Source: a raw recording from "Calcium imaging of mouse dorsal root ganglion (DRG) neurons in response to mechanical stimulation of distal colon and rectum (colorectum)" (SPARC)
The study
The authors remove the mouse colorectum with its spinal nerves and DRGs (T12 to S1), keep them alive in warm Krebs solution, and record how sensory neurons respond to mechanical and chemical stimulation of the colorectum, and in which ganglia they lie.

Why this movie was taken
It is one of many recordings, each of one ganglion and one stimulus. This is the L6 ganglion of a male mouse, 18.1 weeks, zymosan group. From the file name, the stimulus is probably graded colorectal distension (15 to 60 mmHg); onset times are not recorded. VGLUT2 sensory neurons express GCaMP6f, brighter when calcium rises. Only a small share of a ganglion's neurons serve the colon. Top: widefield fluorescence, reduced in size. Bottom: the same field, aligned, showing each spot's rise over baseline relative to its surroundings (black none, white 8%), lightly smoothed. It hides field-wide changes; movement, focus shifts or debris can light it up, and rings or crescents are probably dust. 175 frames, one in 12 of 2100, over about 35 s (timed from this mouse's other recordings), so brief events can be missed. Scale not recorded. Nobody chose it for what it shows; it may be uneventful.

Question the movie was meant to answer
Do any neurons in this ganglion change calcium during the stimulus and, if so, which and when?

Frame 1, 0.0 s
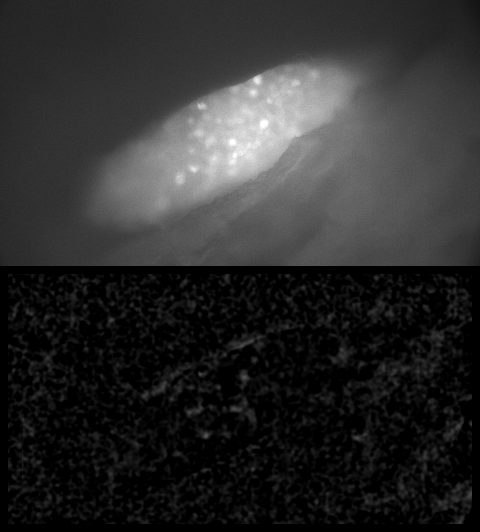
The L6 ganglion holds the cell bodies of sensory neurons, each with one axon that splits into a branch to the periphery and a branch to the spinal cord. A small minority of these neurons supply the colorectum, in mice mainly through the pelvic nerve. When the gut wall stretches, mechanically gated channels in their endings depolarise them, and spikes travel along the axon. Spikes that invade the soma open voltage-gated calcium channels, so GCaMP6f brightens quickly and then dims over roughly a second as calcium is cleared. Graded distension would separate low-threshold afferents from those needing noxious pressure. Zymosan, a yeast cell-wall preparation, is used to provoke or sensitise colonic afferents, so their thresholds may be lowered here.

At this moment the ganglion appears quiet. A few dozen somata stand out, mostly in its middle, above a haze from deeper, unfocused neurons. Their steady brightness mixes GCaMP6f expression, resting calcium and depth, so a bright cell is not necessarily a firing one. In the change map no soma rises clearly: the faint patches among the bright cells are weak, and the streak along the ganglion's upper border suggests slight tissue movement, since similar smudges lie outside the ganglion.

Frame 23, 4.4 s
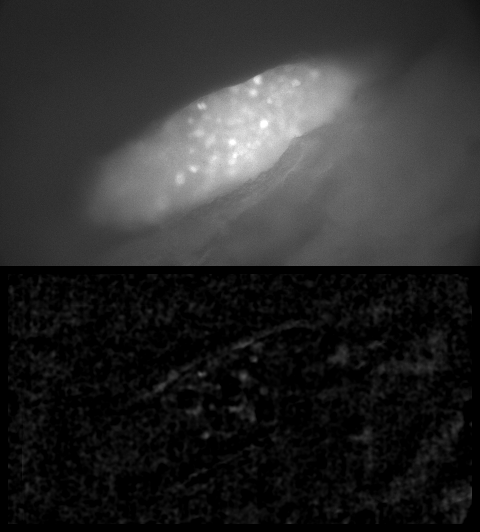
The ganglion stays quiet over these 4.4 s: no soma shows the quick rise and slower decay that a burst of spikes would produce in GCaMP6f. The same faint patches persist among the mid-ganglion somata at nearly constant strength. A neuron would have to fire steadily to hold such a signal, so these patches more likely reflect a small offset from baseline, through tissue position, focus or bleaching, than activity. The streak along the ganglion's upper border also persists, now with a fainter line along the lower border, which supports slight displacement of the tissue rather than calcium entry.

This silence fits sensory neurons at rest, since most DRG somata fire little without input from their endings. It cannot tell us whether distension has begun: the colon may still be unstretched, the pressure may be below threshold, or the few colonic afferents may lie out of focus. Single spikes could also go unseen if their calcium signal is too small.

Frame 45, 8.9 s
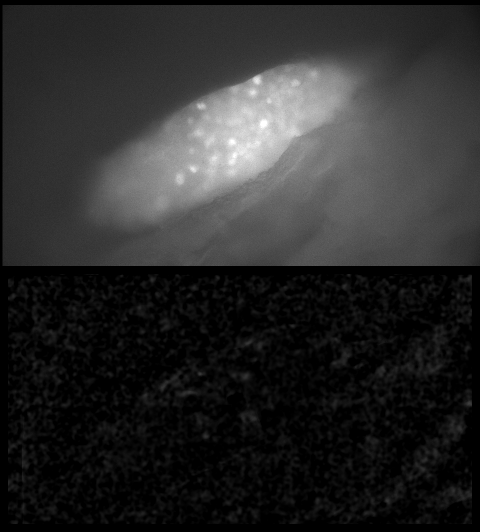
No L6 neuron shows a convincing calcium rise over these 4.5 s, but the ganglion is pulled and held. At about 5.2 s the aligned field, until then without a blank margin, gains one within roughly 0.6 s; after that it widens only slightly up to 8.9 s. A sudden shift that is then held is what a load on the tissue produces, so slow settling of the preparation is an unlikely cause. A pressure step filling the colon could pull this way through the nerve: similar preparations have been distended in 5 s steps from 15 to 60 mmHg (PMC6513768). A change in bath flow could do the same.

The mid-ganglion patches and the streaks along the ganglion's borders weaken together as the tissue shifts, and stay weak. Neurons ending a burst would dim individually, and the capsule edge, which has no somata of its own, would not dim with them, so this supports the earlier reading of a small positional offset. If the pull is a low-pressure step, low-threshold afferents have had more than 3 s to brighten, and none in focus detectably has.

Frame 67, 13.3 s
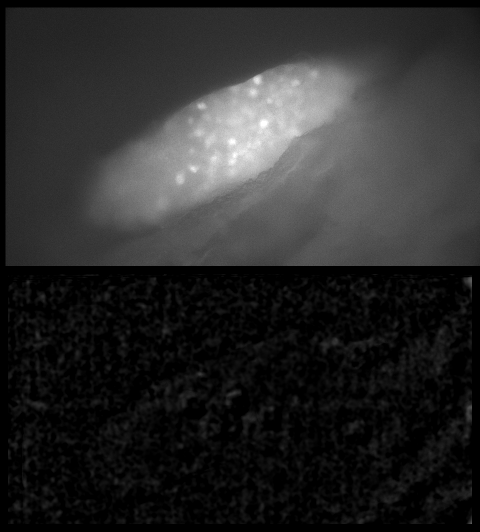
The L6 neurons still give no convincing calcium response while the ganglion is released, rests briefly and is pulled again. The aligned field's blank margin almost disappears by about 10 s, some 4.8 s after the pull began, stays very narrow until about 12 s, then widens beyond its 8.9 s extent by 13.3 s. No soma is left bright after the release, as strong firing during the hold would have left it.

The mid-ganglion patches strengthen together between about 10 and 12 s, as the tissue lies near its starting position, and weaken again as the new pull begins. By 13.3 s short bars stand beside round dark spots. Calcium entering a firing neuron should fill its soma and decay in place, whereas these pairs change with the tissue's position, so they are probably fixed specks on the optics displaced when the image is realigned. A weak response in one cell could still hide among them.

A hold of nearly 5 s followed by a second pull resembles the 5 s distension steps used in similar preparations (PMC6513768). Bath flow or colonic contraction could also move the tissue this way, so the cause is still a guess, and no afferent can yet be called responsive.

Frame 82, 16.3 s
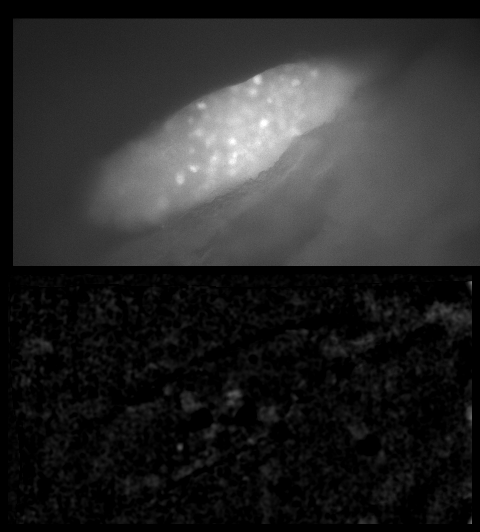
The L6 neurons still show no clear calcium response, while the ganglion is drawn through its largest excursion so far, about four times the first: the aligned field's blank margin widens steadily until about 15.3 s, then nearly holds. From 13.7 s bright patches grow together, each with a dark partner on the same side, including pairs outside the ganglion where there are no somata. That common direction again points to fixed specks on the optics rather than firing cells.

One small signal does coincide with a soma, near the lower border toward the ganglion's tapered end. It rises by about 2% as the displacement grows and persists without a sharp peak and decay, while small spots appear beside other lower-border somata and one near the upper border darkens by a similar amount. The fine texture of the tapered end sharpens over the same seconds, so a slight tilt that brings this side into focus explains the signals better than firing, though a weak sustained response in that cell remains possible.

The excursion might be traction from a filling colon, now pulling harder than in the first, smaller hold, but bath movement would look the same.

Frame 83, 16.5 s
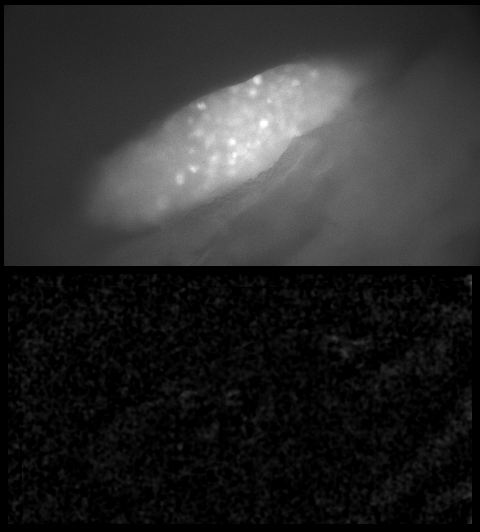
The L6 ganglion springs back towards its earlier position within about 0.2 s, and still no neuron shows a clear calcium response. The aligned field's blank margin collapses to a narrow strip, after an excursion that took some 3 s to build and then held. Most bright and dark pairs fade with it, leaving faint arcs, which supports the reading that displacement produced them.

The spot on the lower-border soma also drops almost to background, and the dark spot near the upper border disappears. In DRG somata GCaMP6f usually takes 1 to 2 s to return to baseline (PMC6513768), and clearance in one neuron would not erase opposite signals elsewhere at the same moment. That makes a sustained response in that soma unlikely, although a small contribution is not excluded.

The quick recoil suggests that a load on the tissue was released. It comes about 6.4 s after the release near 10 s, so a timed source such as pressure steps now seems likelier than spontaneous relaxation of the colon. A repeated disturbance of the bath or preparation could do the same.

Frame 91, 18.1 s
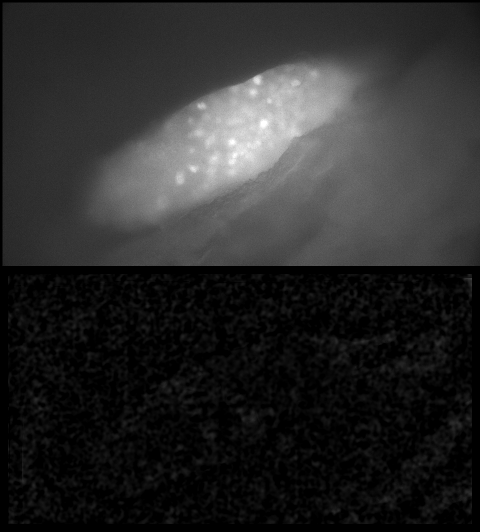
The L6 neurons remain without a clear calcium response as the ganglion settles after its recoil. The aligned field's blank margin stays narrow and shrinks a little further, which is how soft tissue recovers from creep, and whatever load pulled the tissue has not visibly returned.

Broad, weak patches reappear among the mid-ganglion somata, at the ganglion's upper end and beyond its border by 16.7 s and hold until about 17.9 s. Their common timing again points to small changes in position or focus, because colonic afferents firing in the ganglion would not brighten tissue outside it. Their fading in the 18.1 s map is not a biological change, since the raw fluorescence there hardly alters.

The quiet after recoil is informative: strong firing during the pull should have left some somata bright for a second or so as they cleared calcium, yet the lower-border soma shows no such tail. This argues against a large response hidden by that movement, though brief or weak firing could still have been missed.

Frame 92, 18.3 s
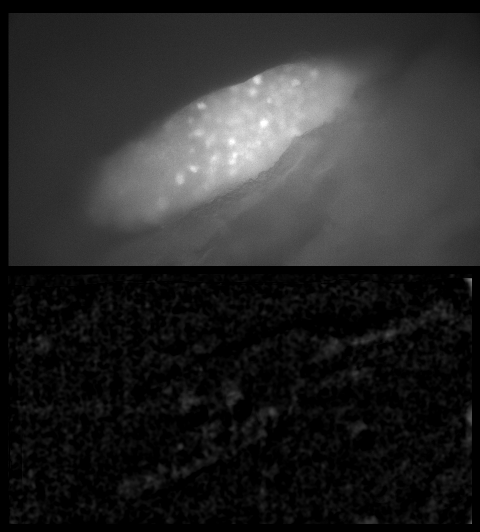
The L6 ganglion is pulled a third time, abruptly, and its neurons still show no clear calcium response. The aligned field's blank margin widens within about 0.2 s, whereas the second pull took some 3 s to build, so the load I described at 18.1 s as not having returned is now back.

Streaks light up along the lower border and along the upper border, continuing past the ganglion's upper end, where there are no clear somata. The tissue has probably tilted or deformed slightly as well as shifted. Bright and dark pairs return with a shared orientation, in the mid-ganglion and outside it, as expected of fixed specks, and no soma fills on its own.

So fast an onset is unusual for colonic smooth muscle, which generally contracts over seconds. Three pulls, beginning about 6 to 7 s apart, fit pressure steps acting through the nerve better than a chance knock to the bath, though a knock cannot be ruled out from one frame. If it was distension, afferent responses could still follow.

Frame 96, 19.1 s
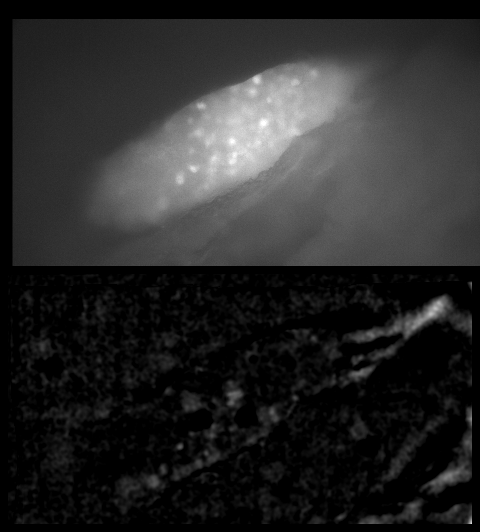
The L6 ganglion is held displaced and is now being deformed, but no neuron shows a convincing calcium response. After the abrupt step, the aligned field's blank margin keeps widening slowly. Bands jump in strength by 18.5 s at the ganglion's upper end and in the tissue beyond it, then grow more gradually. Broad dark areas flank them, so tissue there is probably sliding or stretching relative to the ganglion; calcium entering axons would not readily explain similar bands in the surrounding tissue.

A fast step followed by slow creep is how soft tissue behaves under a maintained load. This makes the brief knock I considered at 18.3 s less likely and fits a held distension pulling through the nerve, though sustained bath movement could do the same.

Small spots along the lower border, some near somata, strengthen slightly. Similar signals accompanied the earlier excursion, so displacement is their simplest explanation, although weak stretch-evoked firing remains possible.

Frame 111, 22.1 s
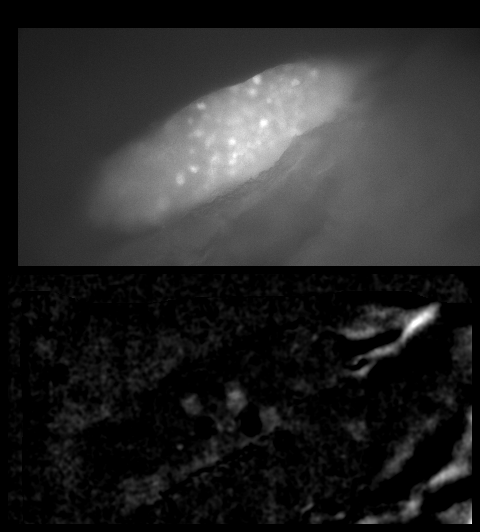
The L6 ganglion keeps creeping under a maintained load, and still no neuron shows a convincing calcium rise. The aligned field's blank margin widens throughout these 3 s, reaching about one and a half times the previous excursion. The bands at the ganglion's upper end strengthen along with the displacement, fast at first and more slowly after about 21 s, so the tissue there probably goes on deforming as the ganglion is drawn along. A held distension pulling through the nerve remains possible, as does a slow drift of the preparation.

The three mid-ganglion patches hold their places while a dark partner shifts with the margin, which supports fixed specks: each patch marks where a speck used to shade the tissue.

The small lower-border spots, including the soma that brightened in the previous pull, fade between about 20 and 22 s although displacement grows. They were strongest when the tissue lay about as far out as in that earlier pull, and the sharpness of the tapered end rose and fell with them, so a tilt that carries these cells through focus is the simplest explanation. Brief, adapting afferent firing could also fade during a hold, but it would not sharpen the tissue around the cell. If distension is being held, no sustained afferent response is detectable here.

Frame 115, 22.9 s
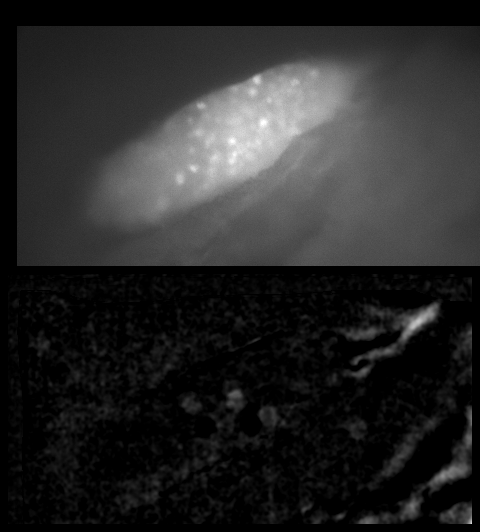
The L6 ganglion has stopped creeping and is starting to move back, and still no neuron shows a convincing calcium rise. The aligned field's blank margin barely changes until about 22.5 s, then narrows slightly by 22.9 s. The bands at the ganglion's upper end and in the tissue beyond it dim together, mostly in the last 0.2 s, so the tissue is probably recovering part of its deformation as the load eases.

The diffuse band along the lower border also fades, just as the fine texture of the tissue there blurs and a thin line appears along the upper border. A small tilt, focus change or motion during the exposure would link these changes; calcium clearance in neurons would not. One mid-ganglion patch now has a rounded, ring-like outline, which further supports a fixed speck rather than a soma.

If distension was held, its pressure may be starting to fall, but a drift of the preparation reversing would look the same.

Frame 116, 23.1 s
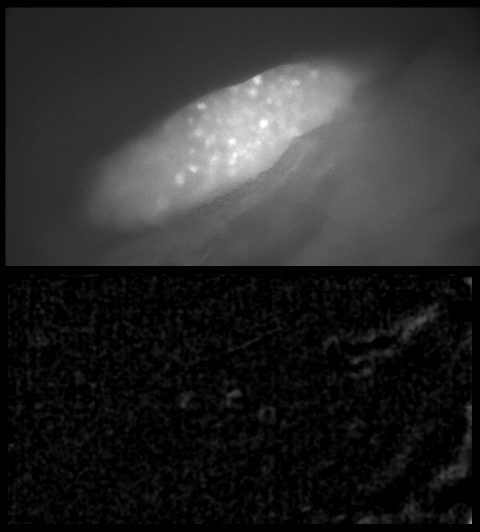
The L6 ganglion recoils abruptly as the load on it is released, and no neuron shows a calcium rise. The aligned field's blank margin loses nearly three quarters of its width in this 0.2 s, far faster than the creep that preceded it. The bands at the ganglion's upper end and in the tissue beyond dim sharply with it, and the faint remainder is mostly the map's averaging of neighbouring frames. The margin left over shows that the tissue has not yet regained its original position.

The texture along the lower border is crisp again, so its blur at 22.9 s was probably motion during the recoil's start. The mid-ganglion patches shrink to thin arcs and a ring, as fixed specks would when displacement falls.

The load came and went abruptly, about 4.8 s apart, and this release follows the one near 16.4 s by about 6.5 s. That makes the slow drift I allowed at 22.1 and 22.9 s less likely. A pressure step applied and then released fits well, although bath or tissue handling could do the same. If this was distension, no neuron responded detectably to its release; a delayed or weak response remains possible.

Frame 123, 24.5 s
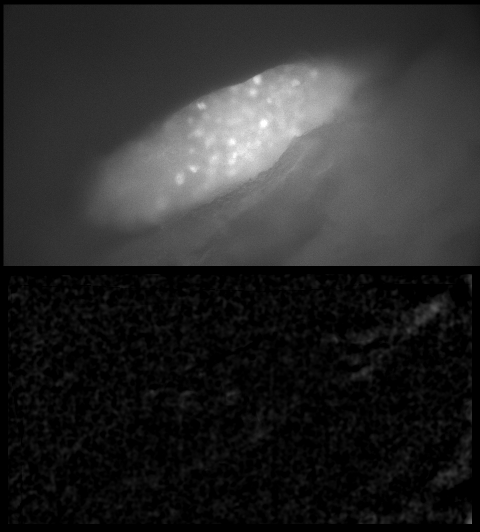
The L6 ganglion finishes its recoil and rests, still slightly displaced, and no neuron shows a convincing calcium rise. The aligned field's blank margin narrows slowly over this 1.4 s after the fast recoil, and the bands at the upper end and in the tissue beyond almost vanish by 23.3 to 23.7 s. The deformation is therefore mostly elastic, with a small remainder that recovers over seconds, as creep does in soft tissue.

No soma stays bright through this rest. Strong firing during the long hold, or a burst at release, should have left a decaying GCaMP6f signal, which in DRG somata usually lasts 1 to 2 s (PMC6513768), so either now looks unlikely, though weak or unfocused afferents could be missed.

The bands reappear faintly in the 24.5 s map, but the ganglion has not moved from its position 0.2 s earlier and the raw fluorescence there is unchanged. The map averages neighbouring frames, so this is no evidence that the tissue has yet been loaded again or has stretched locally.

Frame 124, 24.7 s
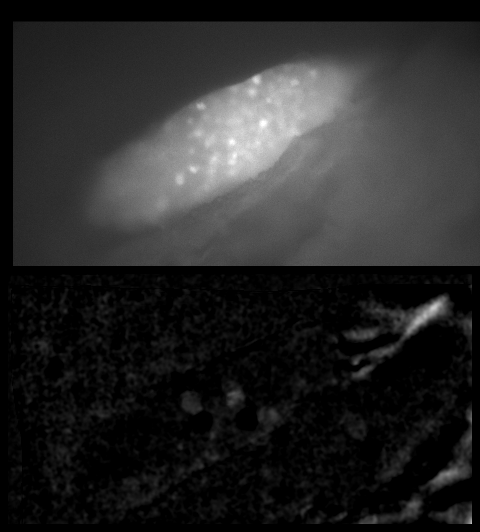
The load on the L6 ganglion builds abruptly for a fourth time, carrying the whole tissue with it, but no neuron shows a convincing calcium rise. The aligned field's blank margin widens several-fold in 0.2 s, while the bands at the ganglion's upper end and in the tissue beyond brighten in place, with broad dark areas beside them. Shift and bands therefore arise together, as expected if one pull both displaces the ganglion and deforms the tissue around its upper end.

Rounded mid-ganglion patches return with dark partners in a shared direction, so they are again fixed specks rather than somata filling with calcium.

This step begins about 6.4 s after the third, and the three earlier pulls were each larger than the last. That fits an ascending series of pressure steps acting through the nerve, and four steps, from 15 to 60 mmHg, have been used in similar preparations (PMC6513768); handling or bath disturbance is a weaker alternative. If this is the highest pressure, both low- and high-threshold afferents should brighten within the next few tenths of a second.

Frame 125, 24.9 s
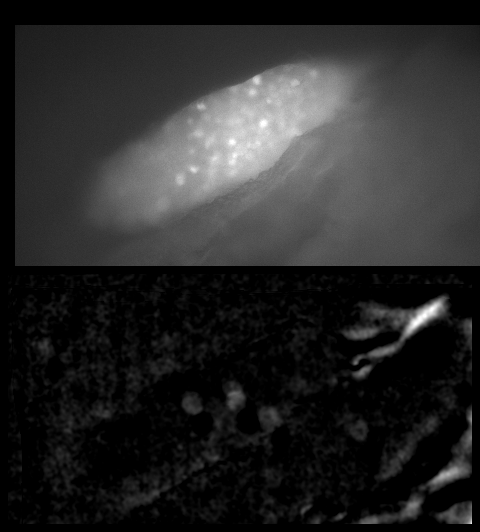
The pull on the L6 ganglion is nearing the end of its fast phase, and no neuron yet shows a convincing calcium rise. The aligned field's blank margin widens by roughly a fifth in this 0.2 s, after growing several-fold in the previous interval. The tissue texture along the lower border, smeared at 24.7 s, is crisp again. As at 22.9 to 23.1 s, motion blur while the tissue moved fast would explain this, though a focus change could too.

The bands at the ganglion's upper end and beyond brighten in place, and a weak, diffuse band returns along the lower border, as in the previous hold. The same pattern recurring under a new load favours deformation over firing neurons. The mid-ganglion patches sharpen without spreading, as fixed specks would.

Any low-threshold afferents have had only a few tenths of a second to fire and brighten GCaMP6f, so this silence is suggestive but not decisive.

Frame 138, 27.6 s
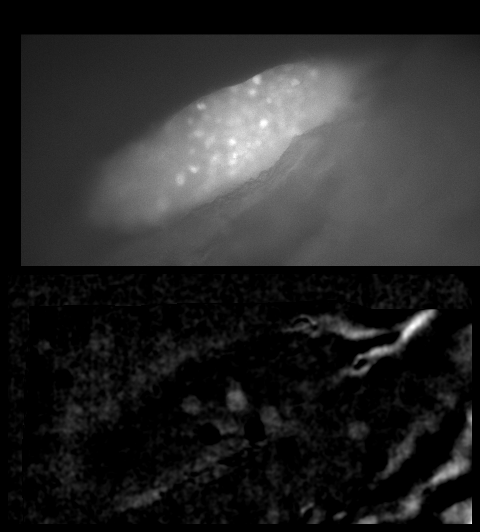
The L6 ganglion creeps further under the fourth load, to its largest displacement so far, and no neuron shows a convincing calcium rise in 2.7 s. The aligned field's blank margin widens by roughly a third, gradually and without recoil. This repeats the fast step and slow creep of the third hold, as expected of soft tissue under renewed tension, perhaps from a held distension pulling through the nerve.

The bands at the upper end go on strengthening with the displacement, and the band nearest the upper border extends into a thin hook. Fixed shading accounts for the mid-ganglion patches, but for only a small part of these bands, so tissue around the upper end probably slides or stretches slightly relative to the ganglion; calcium would not light up tissue with no somata.

Low- and high-threshold afferents have now had time to brighten GCaMP6f, so the silence weighs more than at 24.9 s. The lower-border soma that brightened in the second and third pulls is falling back to baseline, although the pull is now stronger, which again suits a tilt through focus better than a graded response. This focal plane may hold few working colonic neurons, and the moving dark partners could still mask a weak response.

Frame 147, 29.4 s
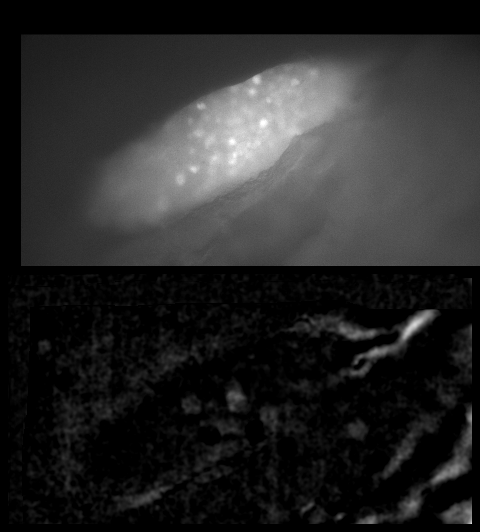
The L6 ganglion stays held under the fourth load with almost no further creep, and no neuron shows a convincing calcium rise. The aligned field's blank margin is essentially unchanged over these 1.8 s, so the tissue has probably stretched close to a balance with the load.

The bands at the upper end and beyond stay steady in the fluorescence itself. They and the mid-ganglion patches look dimmer in the 29.4 s map, but the ganglion has not moved and its fine texture is as sharp as before; the map averages neighbouring frames, so this dimming does not show the load easing or neurons clearing calcium.

The hold has now lasted nearly 5 s. If it was a distension, even slowly adapting afferents, which keep firing during stretch, had several seconds to brighten GCaMP6f. None detectably did, although weak or unfocused responders could be missed.

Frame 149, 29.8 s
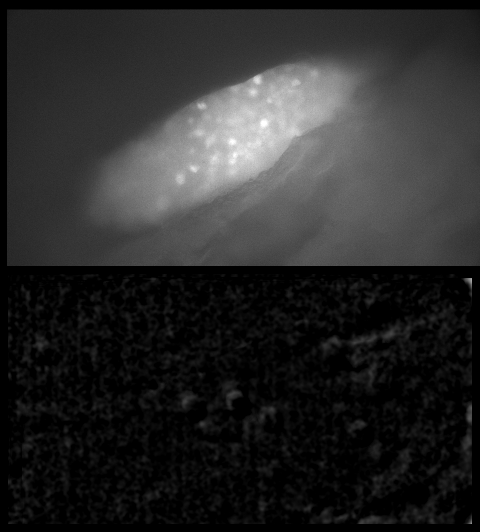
The L6 ganglion recoils as its fourth load is released, and no neuron shows a calcium rise. The aligned field's blank margin loses well over half its width by 29.6 s and narrows a little more by 29.8 s, so the tissue springs back fast and then settles. The bands at the ganglion's upper end and beyond dim together to faint traces, and the mid-ganglion patches shrink to crescents with dark partners, as residual displacement of fixed specks would leave.

The hold lasted about 5 s, and the four releases, near 10, 16.4, 23 and 29.5 s, are about 6.5 s apart. The pulls also grew, roughly as 1 to 4 to 6 to 7. Four ascending holds of about 5 s match the 15, 30, 45 and 60 mmHg steps used in similar preparations (PMC6513768), so these pulls are probably the distensions themselves; a cycling perfusion system would not readily grow stronger each time. No soma is left bright, which argues against strong sustained firing during this hold.

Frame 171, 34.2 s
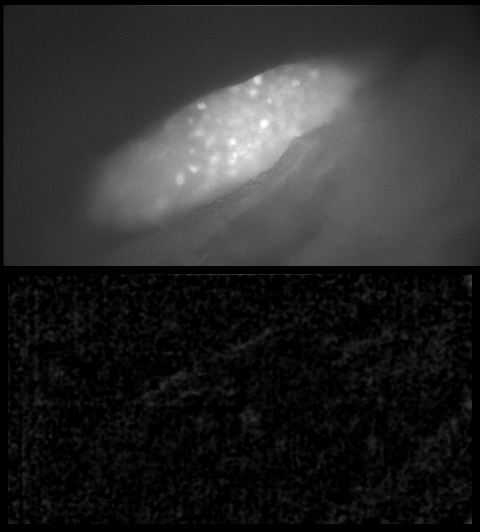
The L6 ganglion recovers slowly after its recoil and is not loaded again, while its neurons stay without a detectable calcium rise. The aligned field's blank margin narrows over these 4.4 s, and the mid-ganglion crescents and upper-end bands fade gradually. Soft tissue recovers from creep this way: a fast elastic recoil, then a slower return. The faint streak strengthening along the upper border resembles the opening seconds, so the tissue is probably near its original position.

The earlier pulls began about 6.5 s apart, so a fifth should have started near 31 s. Its absence argues against continuously cycling perfusion and fits a finite set of four pressure steps, or handling that stopped.

No soma brightens late or is left with a decaying signal. If these pulls were distensions, no neuron in focus responded detectably; weak, brief or unfocused colonic afferents could have been missed.

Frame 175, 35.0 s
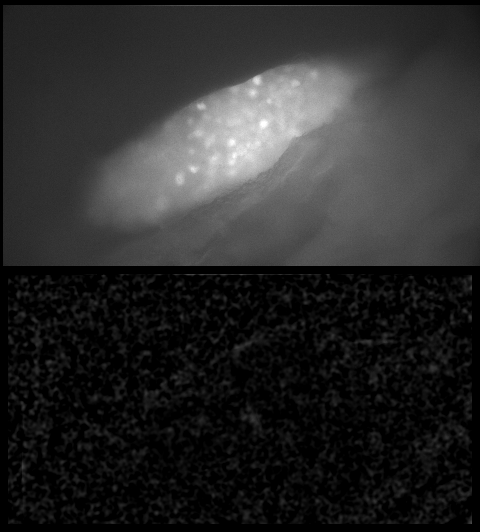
The L6 ganglion ends the recording at rest, and its neurons remain without a detectable calcium rise. The streak along its upper border holds until about 34.8 s and then weakens by 35.0 s, when a coarser grain appears across the whole field, including areas with no tissue. That grain is probably noise, perhaps because the last frame is smoothed less, and should not be read as many neurons flickering. One weak patch persists near the lower mid-ganglion somata, but it neither rises sharply nor decays as a burst-driven GCaMP6f signal would.

No further pull comes, about 5 s after the last release, which fits the finite series I suggested at 34.2 s. Over the whole movie, the tissue was pulled repeatedly, but no neuron in view responded convincingly. If those pulls were distensions, the colonic afferents here may have been absent from this focal plane, below threshold, or too weak to detect. Silence here does not show that L6 lacks colonic neurons.

